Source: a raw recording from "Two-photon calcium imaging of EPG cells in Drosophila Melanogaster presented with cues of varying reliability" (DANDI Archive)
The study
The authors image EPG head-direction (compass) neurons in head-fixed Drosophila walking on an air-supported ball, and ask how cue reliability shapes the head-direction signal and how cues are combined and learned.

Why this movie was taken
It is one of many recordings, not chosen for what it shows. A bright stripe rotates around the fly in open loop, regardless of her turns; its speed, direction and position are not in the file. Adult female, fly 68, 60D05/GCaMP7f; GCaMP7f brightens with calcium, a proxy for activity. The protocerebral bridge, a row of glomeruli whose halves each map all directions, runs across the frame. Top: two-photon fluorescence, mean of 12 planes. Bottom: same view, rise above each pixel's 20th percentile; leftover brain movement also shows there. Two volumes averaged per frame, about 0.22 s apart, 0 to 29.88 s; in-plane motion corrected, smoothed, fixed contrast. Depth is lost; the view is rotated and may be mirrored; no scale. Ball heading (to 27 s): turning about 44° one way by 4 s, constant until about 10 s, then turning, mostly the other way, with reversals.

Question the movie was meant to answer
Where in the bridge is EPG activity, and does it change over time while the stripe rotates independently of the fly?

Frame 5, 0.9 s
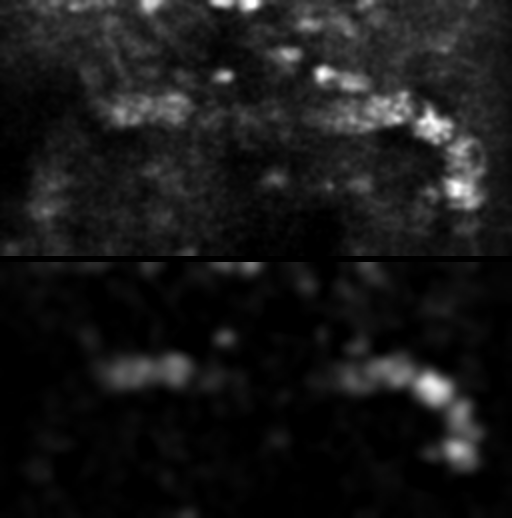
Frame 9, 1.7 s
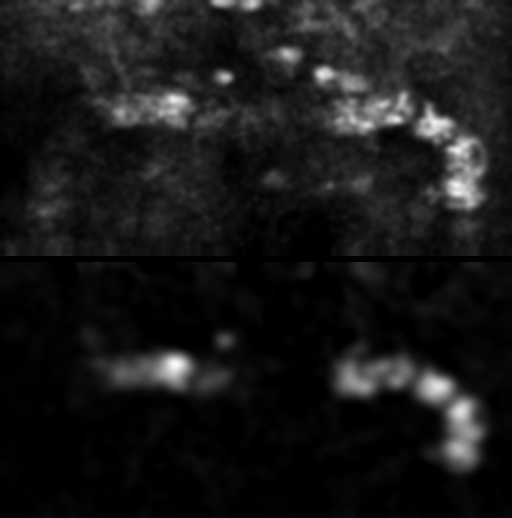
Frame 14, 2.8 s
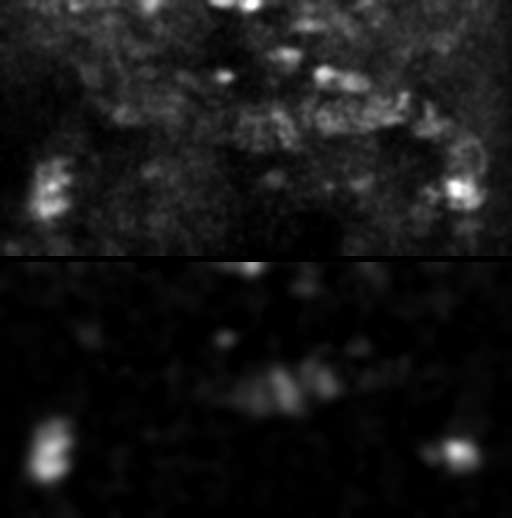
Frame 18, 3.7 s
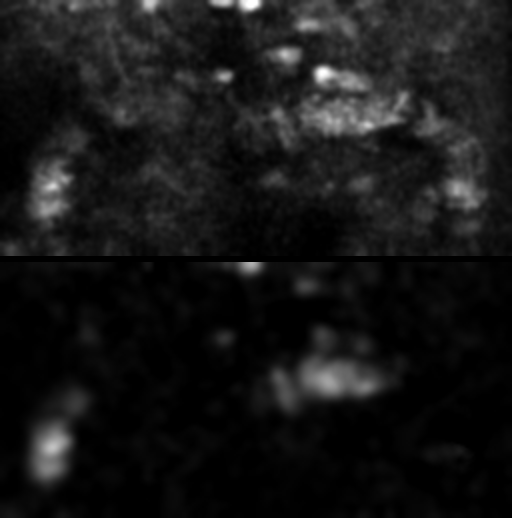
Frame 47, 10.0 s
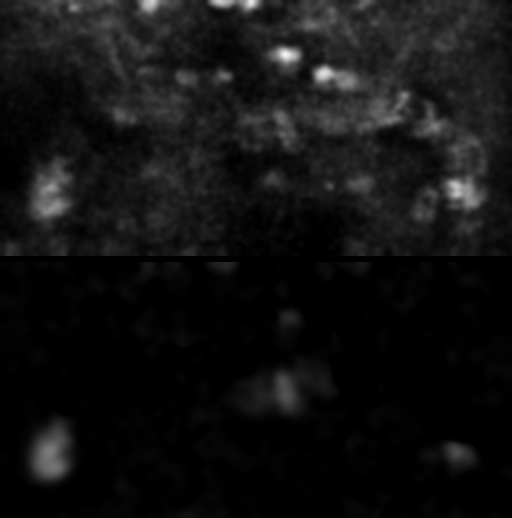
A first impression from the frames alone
Splits, backsteps and seam holds involve one ring position and recur at one phase of the 3.7 to 3.8 s beat. Seen: the competing peak during splits (about 0.4, 7.4 to 8.1, 11.6 to 11.8 s, weakly 18.8 to 19.2 s) occupies the same glomeruli as the bump after the backsteps (14.4 to 14.6 and 22.0 to 22.9 s): the second half's outermost glomerulus plus the first half's inner ones. Stepping on from 0.4 s by 3.7 to 3.8 s gives about 4.1, 7.8, 11.5, 15.3, 19.0, 22.7 and 26.4 s. Every split falls close to this series, and so do the seam holds near 15.3, 22.6 and 26.2 s; only 4.1 s is nearly clean, with a faint outermost glomerulus. Inference: at one recurring stripe position, visual drive may weaken or favour this direction, so the bump waits there if it has not yet left, and a second peak grows there if it has. That would make splits and backsteps two outcomes of one event. The notes treat them separately. Alternatives: a fixed anatomical bias of this ring position, or a change in stripe speed.

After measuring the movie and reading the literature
Compass activity splits near the seam, not only there
As a stripe circles a fly, her compass activity moves in holds and jumps, and the three clear split episodes in this movie light the same patch of the bridge; other recordings show splits elsewhere too, so that place is at most favoured, and why is untested.

The claim that splits, backsteps and holds are outcomes of one event at one stripe position needs stripe angle, which the files lack. That test cannot be run. The tests that could be run support a narrower statement.

EPG compass neurons carry one bump of activity per bridge half. In this movie the halves agree (correlations 0.71-0.93 by position), and in 3 of 3 clear split episodes (0.44, 7.42-8.29, 11.56 s) one of the two peaks is P, the left innermost and right outermost glomeruli. The 11.56 s frame passes only one of two scalings, and a fourth split near 19 s is below threshold. A small split at 28.57 s lies elsewhere. Both backsteps end on P. In-plane movement does not explain this. Averaging two volumes could make the one-frame splits, less plausibly the five-frame one.

The shared phase is weaker. The bump crosses from outer/innermost to middle glomeruli every 3.82 s (residual SD 0.09 s), so anything near the crossing keeps the beat. Splits and 2 of 3 hold ends fall there. Backsteps come earlier by about 0.15-0.25 of a cycle, and P is above half-maximum in 41% of frames, so hold matches are easy. A P transient at the crossing passes in both halves at only 1 of 7 (p = 0.33).

The same fly with a slower beat shows a P split at one crossing (12.7 s), but at 4.14 and 9.81 s the peaks are 0 and 4. This meets part of the reader's own refuting condition.

Other flies are mixed. Fly 64 has a rise at P, in the mean of both halves, at 8 of 8 crossings. With each half required it is 6 of 8, position 6 does equally well, and p = 0.02-0.036 would not survive correction. Fly 63 shows none at 10 crossings. Fly 66 is non-specific. The closed-loop movie of fly 52 has 16 of 183 frames flagged, at several positions, so splits do not need an open-loop stripe; I had earlier called it clean by eye, wrongly.

The safest account, inferred, is slide-or-jump behaviour of a ring attractor. The nearest paper opened, PMC5306390, models sliding, jumping, discrete dwelling and irregularity where the bridge breaks the ring; PMC9286743 models two-place transitions for large shifts. Not covered is that P lights before the bump settles in the middle group; its cause (seam anatomy, a missing LED panel, a display wrap) is untested. The source passages read do not mention splits; Extended Data Fig. 7 was unavailable.

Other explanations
1. Reader's version: one stripe position weakens the drive; holds and splits are two outcomes of one event (about 10%). For: splits and 2 of 3 hold ends lie within about 0.12 of a cycle; one top-row LED panel on the fly's right was removed. Against: backsteps earlier by about 0.15-0.25 of a cycle; same-fly splits at 0 and 4; P nearly silent in the first two cycles of other5; P transient negative in the main movie. Decisive test (stripe angle) cannot be run.
2. Fixed anatomical bias at the seam (about 20%). For: P-side activity in flies 68 and 64, whose hop times differ by 1.6 s on nearly equal beats. Against: flies 63 and 66 show no specific P effect; cross-fly glomerulus matching is approximate; start position unknown.
3. Display wrap or discontinuity (about 5%). Beats of about 3.8, 5.6-5.8 and 1.94 s are about 4-6% shorter than nominal 90, 60 and 180 deg/s would give. Inference only; untestable here.
4. Averaging and projection (about 5% for the clear episodes). Two volumes per frame, calcium decay and the 12-plane mean can blend a jump into two peaks, enough for one-frame events (0.44, 11.56 s). Blending outer and middle groups would not by itself light P, but an unresolved fast sweep through P could. The five frames at 7.42-8.29 s are too long for frame blending. The bottom panel's 20th-percentile baseline is not the cause: the top panel was used.
5. Brain motion. In-plane shift near hops equals the mean (0.18 px main; 0.12 versus 0.11 px fly 64). Axial motion cannot be tested in a plane mean; agreement of the two distant parts of P argues against it.

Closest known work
Nearest: PMC5306390 (passages opened), spiking model of the whole bridge. Same: the bump slides or jumps when a stimulus moves, dwells in discrete modes, and is irregular near +/-180 deg where the bridge's linear shape breaks radial symmetry. Differs: simulation. Left as new: recorded splits that often include the seam glomeruli, in 30 s clips, with no cause shown.
PMC9286743 (passages opened): for shifts above about 90 deg the bump first appears at the new place and then vanishes at the old one; cites Seelig and Jayaraman 2015 and Kim et al. 2017 for similar data. Differs: abrupt cue change, second peak at the target.
PMC5440168 (passages opened): EPG bridge imaging, one bump per half; cites cue jumps resetting the bump.
PMC12321575 (passages opened): source.
PMC10354184 (search abstract only): stimulus history in monarch compass cells.

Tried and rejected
In-plane motion. Repeated frames: none. Saturation: 0.07% of bottom-panel pixels at 255. Mean phase slope as the beat: rejected, near-half-turn hops unwrap ambiguously (6.27 s); harmonic fit used. P transient locked to the hop in the main movie: p = 0.33. Requiring both halves separately and scanning all 8 positions, both hop directions and five movies: fly 64 falls to 6 of 8 and position 6 does as well as P; fly 66 is non-specific. Some low p values elsewhere (fly 64 B-to-A position 6; fly 66 B-to-A positions 4-5; fly 63 B-to-A position 3) probably include normal passage of the bump, a further limit of this test. Fly 64 per-frame count (15 of 19 second peaks at P) is not used: several frames per event and low dF/F at P. Closed-loop movie judged by eye as split-free: wrong, corrected with the detector.

